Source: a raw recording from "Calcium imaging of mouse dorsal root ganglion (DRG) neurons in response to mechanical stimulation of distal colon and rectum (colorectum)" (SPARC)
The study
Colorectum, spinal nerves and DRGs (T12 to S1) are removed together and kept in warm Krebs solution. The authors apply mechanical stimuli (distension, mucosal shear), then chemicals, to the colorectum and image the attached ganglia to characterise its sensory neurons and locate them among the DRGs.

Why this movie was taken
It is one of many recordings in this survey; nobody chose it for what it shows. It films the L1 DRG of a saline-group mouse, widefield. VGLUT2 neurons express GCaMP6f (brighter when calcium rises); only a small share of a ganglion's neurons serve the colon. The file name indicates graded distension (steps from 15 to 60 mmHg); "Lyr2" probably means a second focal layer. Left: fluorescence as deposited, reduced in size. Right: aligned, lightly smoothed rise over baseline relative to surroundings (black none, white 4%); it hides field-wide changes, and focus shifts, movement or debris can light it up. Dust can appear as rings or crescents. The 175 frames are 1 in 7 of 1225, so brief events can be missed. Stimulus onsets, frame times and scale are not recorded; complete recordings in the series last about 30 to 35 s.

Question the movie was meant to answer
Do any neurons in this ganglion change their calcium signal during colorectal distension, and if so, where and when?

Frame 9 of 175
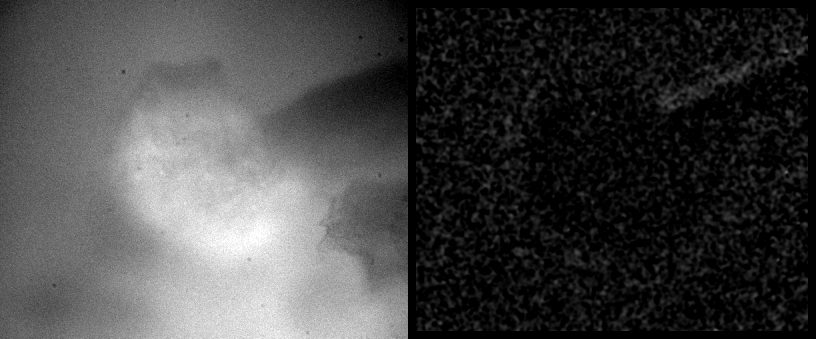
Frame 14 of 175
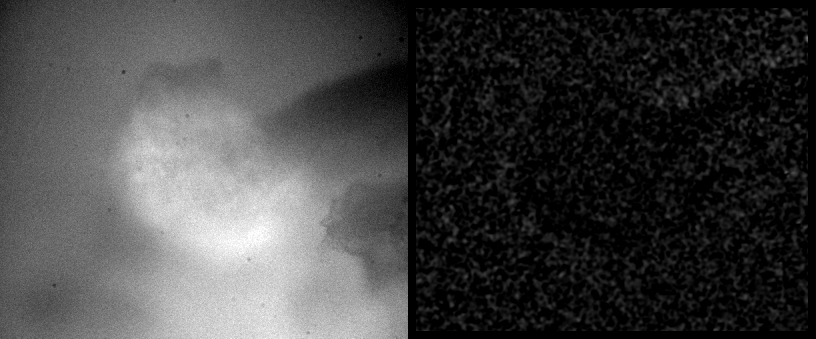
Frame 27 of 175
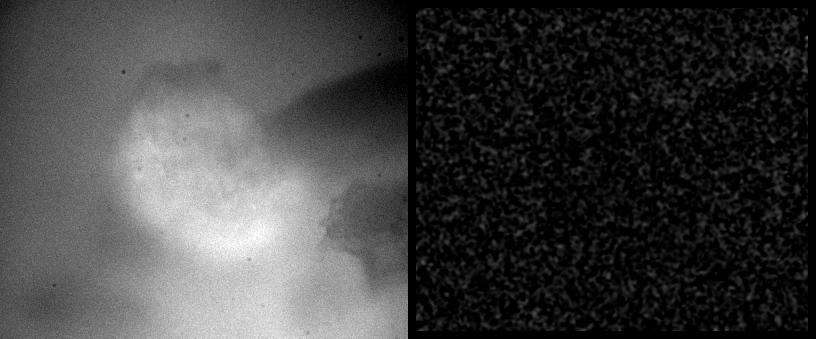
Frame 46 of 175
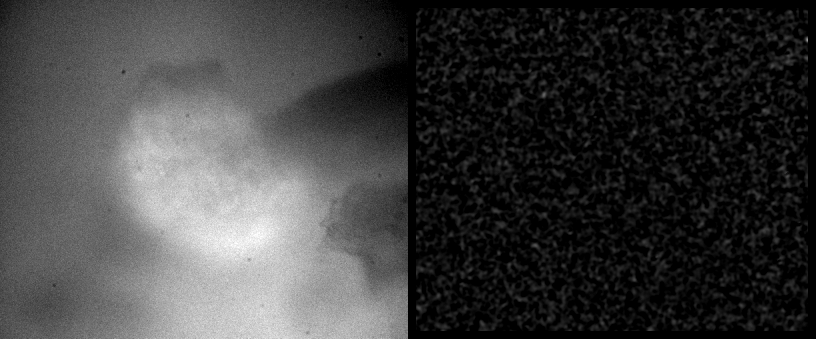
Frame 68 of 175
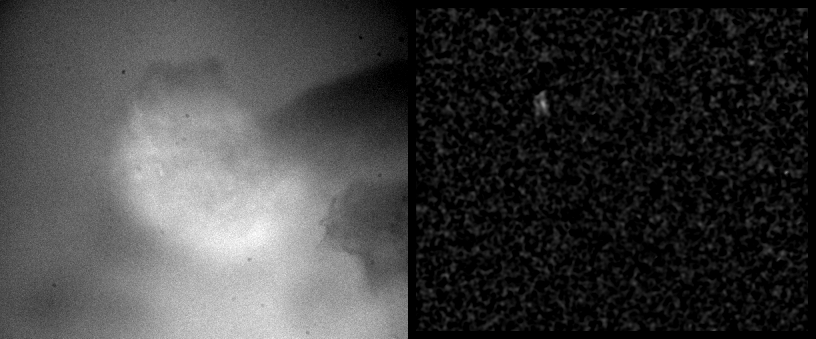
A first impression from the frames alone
Ganglion movement forms a regular four-step record that can stand in for the missing stimulus trace. Basis: displacement from my notes, near frames 8 to 32, 40 to 65, 73 to 98 and 105 to 130. The onsets are almost evenly spaced and releases are similar, as a programmed stimulator would give. In the frames, pinpricks at fixed dust sites are strongest together in the fourth hold (110 to 125) and nearly vanish at 130, independently supporting shared movement. Known: a similar preparation used four five-second steps. Inference: pressure pulls the ganglion through the nerves, so unannotated recordings in the survey could be timed from motion.

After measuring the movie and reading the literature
Ganglion movement reveals when the colon was inflated
The filmed nerve ganglion shifts sideways in four timed steps; the same spacing appears in three other colon-inflation recordings (one starting later) and in neither of two recordings without inflation, so movement can show when, but not how hard, the colon was inflated.

Limits first: no pressure or valve trace exists to test against, and one of the three other distension recordings fits only after a delay chosen by looking.

When the mouse colon is inflated in this preparation, the attached ganglion moves. In this recording it moves four times, holds each position and moves back. Half-rises fall at kept frames 8.3, 42.2, 72.8 and 105.4 and half-falls at 32.3, 64.6, 97.5 and 129.9; the steps grow from 1.31 to 3.23 displayed pixels against noise of about 0.12. Dust fixed to the camera stays still, so tissue moves, not the camera, and frame sampling or display processing cannot have produced it. The pinpricks are that dust, displaced by the display's alignment; they are a consequence of the motion, not separate evidence (inference).

The spacing repeats. The other recording of this ganglion matches at zero delay (R 0.97). The L6 ganglion of another mouse looks almost still because its file was already aligned, but its black padding stores the correction and changes at 8/32, 40/65, 73/98 and 105-106/130. The T13 ganglion of a third mouse, labelled 'probably' distension, fails at zero delay (R 0.18) but matches 16 frames later (R 0.80), with edges visible near frames 48 to 146. That supports its label. Neither of two shear recordings shows the pattern; an added staircase would have ranked first from 0.3 and 0.1 pixel.

A shared programmed series explains this best: the paper describes 15, 30, 45 and 60 mmHg in 5-s steps, run by the image-capture program. Holds equal 5 s only at about 34 frames per second, which is not recorded (inference).

Two parts of the first reading are not supported. Displacement does not measure pressure: in L6 the third shift is smaller than the second. Pulling through the nerves is untested: ganglion and neighbouring tissue move by similar amounts, which suggests that the whole preparation shifts. Absolute start time also differs between recordings, and some files are partly aligned, including seven jumping frames in Lyr1, so each file needs its own check.

The motion is not new. The nearest paper, PMC7991386, reports shifts of 30-50 um as an artefact and, by its caption, plots them for a distension protocol. What is left as new is using motion or padding as a stand-in stimulus record; seven searches found no such use. It is a helpful annotation method for public data, with little new biology.

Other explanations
1) Nerves pull the ganglion (first reader): about 25% as main route, untested; all three visible tissue pieces move nearly together, though neighbours could be tethered too.
2) Whole preparation pushed or pulled by the swelling colorectum, cannula or fluid: about 65%; inferred from near-rigid motion, untested.
3) Valve or flow disturbance rather than pressure: about 10%; motion lasts throughout each hold and 2 of 2 shear movies lack the steps. It would still mark stimulus timing.
4) Camera, stage or file artefact: excluded for main by static dust. It does explain the jumps in Lyr1 hold 4, where dust and tissue move together by 1-3 px, probably incomplete alignment before deposit (inference).
5) Gut contraction: under 3%; would not share one spacing across three mice.
6) Chance match in T13: about 10%; one delay of 175 was chosen, but the peak is sharp and above both shear movies' best (0.80 against 0.55, 0.46).

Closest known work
Nearest: PMC7991386 (opened): same laboratory, preparation and protocol; plots image shift during a distension protocol (caption). Left as new: using the shift, or the padding left by alignment, as a stand-in stimulus record, and its common spacing in 4 recordings from 3 mice.
PMC6513768 (opened, passages): same 5-s stepped distension; says DRG translation must stay within a few microns and that computer-controlled valves were introduced for that; no displacement trace in passages read.
PMC6305597, PMC9142688, PMC5559509, PMC9265215 (not opened; abstract openings only): motion correction in imaging; none of the openings proposes motion as a missing stimulus record.

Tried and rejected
A first dust control with a loose mask (6,827 px) appeared to move up to 0.6 px; the mask included tissue edges, and single specks did not move. A registration script failed on an unsupported argument, rerun in a check. Regions for the three vertical-panel movies were first misplaced, redrawn. My first report called T13 a failure: uncorrected positions and zero-lag tests gave no match; lag-free search on the fixed-pattern-corrected trace reversed this. In L6, deposited positions hide most of the staircase because the file was aligned; padding shows it. Shear L1 dx gave rank 4/175 for the staircase (r -0.45) before fixed-pattern correction, from slow drift under 0.05 px; with correction it is rank 37. Jitter correlation between Lyr1 and Lyr2 was inconclusive, so it is unknown whether they are simultaneous or separate trials. The cell at (135,104) in main rises from about frame 48, after the hold-2 ramp began; not pursued.

